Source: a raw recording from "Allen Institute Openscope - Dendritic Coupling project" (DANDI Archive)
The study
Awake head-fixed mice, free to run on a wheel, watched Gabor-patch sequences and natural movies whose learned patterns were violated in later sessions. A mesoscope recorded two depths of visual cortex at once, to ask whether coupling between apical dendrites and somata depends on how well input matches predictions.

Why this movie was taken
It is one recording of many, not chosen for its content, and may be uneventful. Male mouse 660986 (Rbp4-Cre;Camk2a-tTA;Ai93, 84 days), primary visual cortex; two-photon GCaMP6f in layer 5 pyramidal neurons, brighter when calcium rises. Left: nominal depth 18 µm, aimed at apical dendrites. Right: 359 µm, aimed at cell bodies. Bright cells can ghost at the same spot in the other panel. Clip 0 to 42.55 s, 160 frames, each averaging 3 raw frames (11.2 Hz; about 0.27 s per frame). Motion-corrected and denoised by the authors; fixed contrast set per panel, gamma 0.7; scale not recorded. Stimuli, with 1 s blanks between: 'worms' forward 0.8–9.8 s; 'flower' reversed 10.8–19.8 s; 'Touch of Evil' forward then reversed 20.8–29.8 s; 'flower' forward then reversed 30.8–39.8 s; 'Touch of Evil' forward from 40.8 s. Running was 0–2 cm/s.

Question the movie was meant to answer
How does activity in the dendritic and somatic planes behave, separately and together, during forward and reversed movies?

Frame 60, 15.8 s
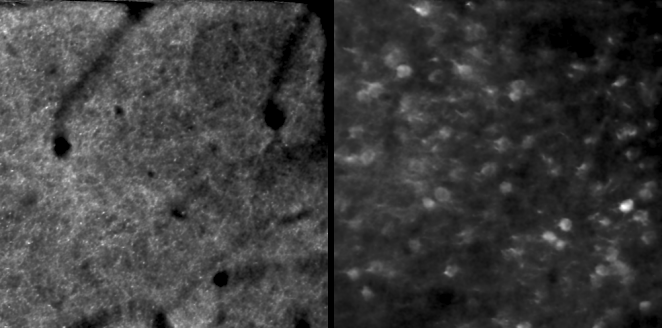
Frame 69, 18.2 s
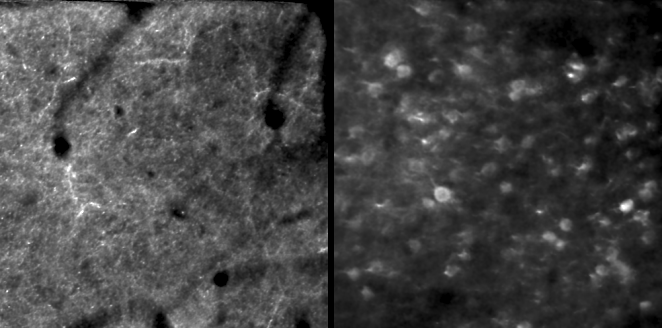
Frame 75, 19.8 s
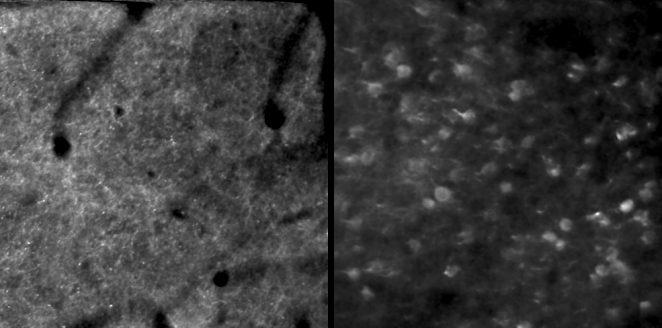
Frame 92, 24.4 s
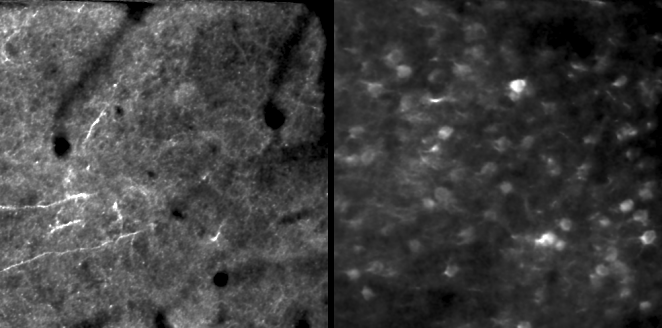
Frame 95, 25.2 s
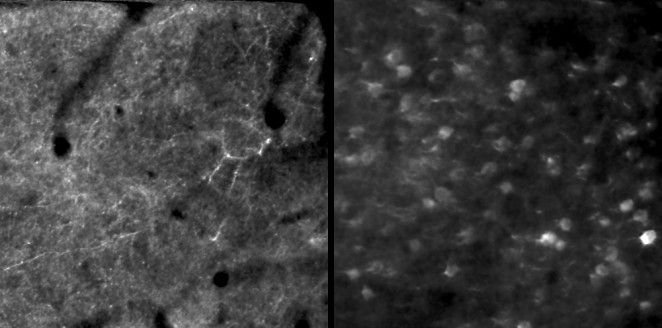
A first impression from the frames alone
One layer 5 soma is active only during 'flower', twice per presentation, with about 3 s between events both times. Seen: this soma and its proximal dendrite brighten at about 13.9-14.5 s and again, more weakly, near 16.9 s in reversed 'flower'. They brighten at 34.5-35.1 s and again near 37.5 s in the forward-then-reversed 'flower' block. In the frames shown from 'worms' and 'Touch of Evil' the soma stays near its resting level. Both pairs are about 3 s apart, at similar delays from onset (roughly 3-4 s and 6-7 s). Inference: the neuron may be tuned to content shared by both 'flower' presentations, such as a recurring image, texture or motion energy. It does not simply follow one direction. A response to a single image should mirror its timing under reversal, so the preserved interval could instead reflect time since onset, a repeated scene element or chance. Two presentations cannot decide.

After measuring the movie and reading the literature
Two overlapping cells mistaken for one movie-selective cell
A cell that seemed to fire twice, about three seconds apart, in each showing of a flower movie is really two overlapping cells; both were active mostly during that movie, also in a recording four days earlier, but there were only three full showings and no fixed timing.

The test that would settle frame-locking, many repeats aligned to movie frame, cannot be run on these clips, so what drives these cells is untested.

The first reader saw one layer 5 soma brighten twice in each 'flower' presentation, about 3 s apart. All four brightenings are real (ΔF/F 0.5-1.0, noise about 0.015), but only 3 of 4 belong to one cell. Those share a footprint with a tapering dendrite (r 0.96-0.97). The fourth is a round body about 5 px to the left (r about 0.57). A two-footprint fit assigns it to a neighbour, B, leaving cell A a small shoulder. Factorisation given no templates finds the same two bodies at three or four components, though not at two. The surrounding tissue stays in focus. The '3 s interval' dissolves: gaps are 3.2 and 2.4 s, and the second joins two neurons. Nor is A silent elsewhere: one weak event, about one fifth as large, falls in 'Touch of Evil'.

A preference for 'flower' is probable but thinly sampled. A fires strongly in 3 of 3 full 'flower' showings and weakly once in 9 full showings of other clips, over three days in the same field; B fires clearly in 2 of 3 'flower' showings. The independent session, four days earlier, has one 'flower' showing, and circular shifts give p 0.069 for A and 0.15 for B. The main movie alone is at chance. Leaving this spot out, clip preferences of 35 ROIs still correlate between the two sessions ('flower' rho 0.49, p 0.010; 'Touch of Evil' 0.53; 'worms' 0.62), but the count selective for 'flower' in both is only 3 (0.82 expected, p 0.028), and none at a stricter cut. In another mouse, 'flower'-only ROIs exceed chance but 'Touch of Evil'-only ROIs do not.

Could processing have produced it? Averaging three frames and shrinking the image coarsen timing and bring the two bodies closer, which helped them pass as one; the optical section probably also mixes them. The authors' denoising might sharpen footprints, but would not place separate bodies at different times in two sessions. The 42 s excerpt is the main limit: it makes exclusivity look stronger than it can be shown to be.

A's onset is 2.4 s into forward 'flower', 3.1 and 6.2 s into reversed 'flower' and 3.7 s into the mixed block, fitting neither elapsed time nor exact mirroring; population alignment was inconclusive.

Nearest work opened: PMC8397766, sparse L2/3-to-L5 events to a 'Touch of Evil' clip that drift over weeks; also PMC8397750 and PMC10619982. What is left as new is this one pair of cells under reversed playback. The useful result is the correction that two cells were merged.

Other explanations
1. Chance, with the cell picked from many. For: main-movie count at chance; A and B individually p 0.069 and 0.15 in the second session. Against: recurrence there, and population preferences that carry over without this spot. Probability 0.22.
2. One cell seen at a shifted focus at 36.9 s. For: centres only about 5 px apart. Against: local similarity at frames 137-142 is 0.955-0.976 (median 0.966), while planes nominally 12 and 4 µm away on other days give 0.856 and 0.748 (those also differ by day, so this is a rough sensitivity check). Probability 0.06.
3. Fixed 3 s spacing or time since onset. Against: A's main peaks come 2.7, 3.1 and 3.7 s after onset; intervals 3.2 and 2.4 s, the second between two cells. Probability 0.05.
4. One image whose timing mirrors under reversal. For: A's onset at about 2.4 s forward and 6.2 s reversed nearly mirror within 9 s. Against: a residual of 0.4 s plus twice the response delay; the 3.1 s reversed event has no forward counterpart in A; the mixed block's switch time is not given; population alignment was inconclusive. Undecided, 0.3 for at least one event.
5. Running or arousal, or 'flower' being first in rec_15985096. For: in that session they are confounded with a single showing. Against: main-movie running was 0-2 cm/s with 'flower' second and fourth; running continued through other clips in rec_15985096. Probability 0.07.
6. Crosstalk from the dendritic plane. Against: soma-shaped; the same spot on the left changes only diffusely, also when the soma is quiet. Probability 0.02.

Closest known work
Nearest: PMC8397766 (opened in passages): V1 neurons, including L5, give sparse time-distinct events to a 'Touch of Evil' clip, with peaks gained or lost over weeks. Same: sparse events and changing peaks. Differs: one clip, many repeats, no reversed playback.
PMC8397750 (opened in passages): V1 L2/3 neurons respond to a repeated natural movie with sparse, precisely timed episodes, usually several per neuron, stable in time but not gain across weeks. Differs: L2/3, one movie, no reversal.
PMC10619982 (opened in passages): nearly all thalamo-cortical neurons are movie-selective, and visual-cortex selectivity largely survives scrambled order. Differs: electrophysiology, scrambled not reversed.
PMC10192216 and PMC10860604 (opened in passages): same mouse line, ROIs tracked across days; no natural movies.
PMC6974354 (abstract only): L5 soma-tuft coupling.
Left as new: only this pair of cells, and a clip preference seen in both forward and reversed playback, with three full showings.

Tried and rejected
Against or neutral to the reading:
- Main-movie-only count of ROIs selective in both 'flower' showings: 1 against 1.0 by chance, p 0.67.
- Single-cell circular shifts in rec_15985096: A 0.069, B 0.15, joint 0.063. B's test is weakened by its decay running past the window.
- Population 'flower' count without this spot: p 0.028 at the original cut and activity threshold, 0.062 at a looser cut, 0 ROIs at a stricter one, p 0.23 at a higher activity threshold. The earlier 4 of 36, p 0.005 included this spot.
- rec_15984592: 'flower' excess holds over 12 settings (4-8 ROIs, p at most 0.005), 'Touch of Evil' never exceeds chance (p 0.29-0.86).
- Two-component factorisation merges A and B.
- Mirror versus elapsed time: positive control diagonal 0.14 against 0.03 mean, but reversed versus forward 'flower' near 0 on both diagonals. Event times of other 'flower' ROIs too few.
- Rise at the end of rec_15985144 not assignable.
- Registration attempts in checks failed on a library argument and were redone.

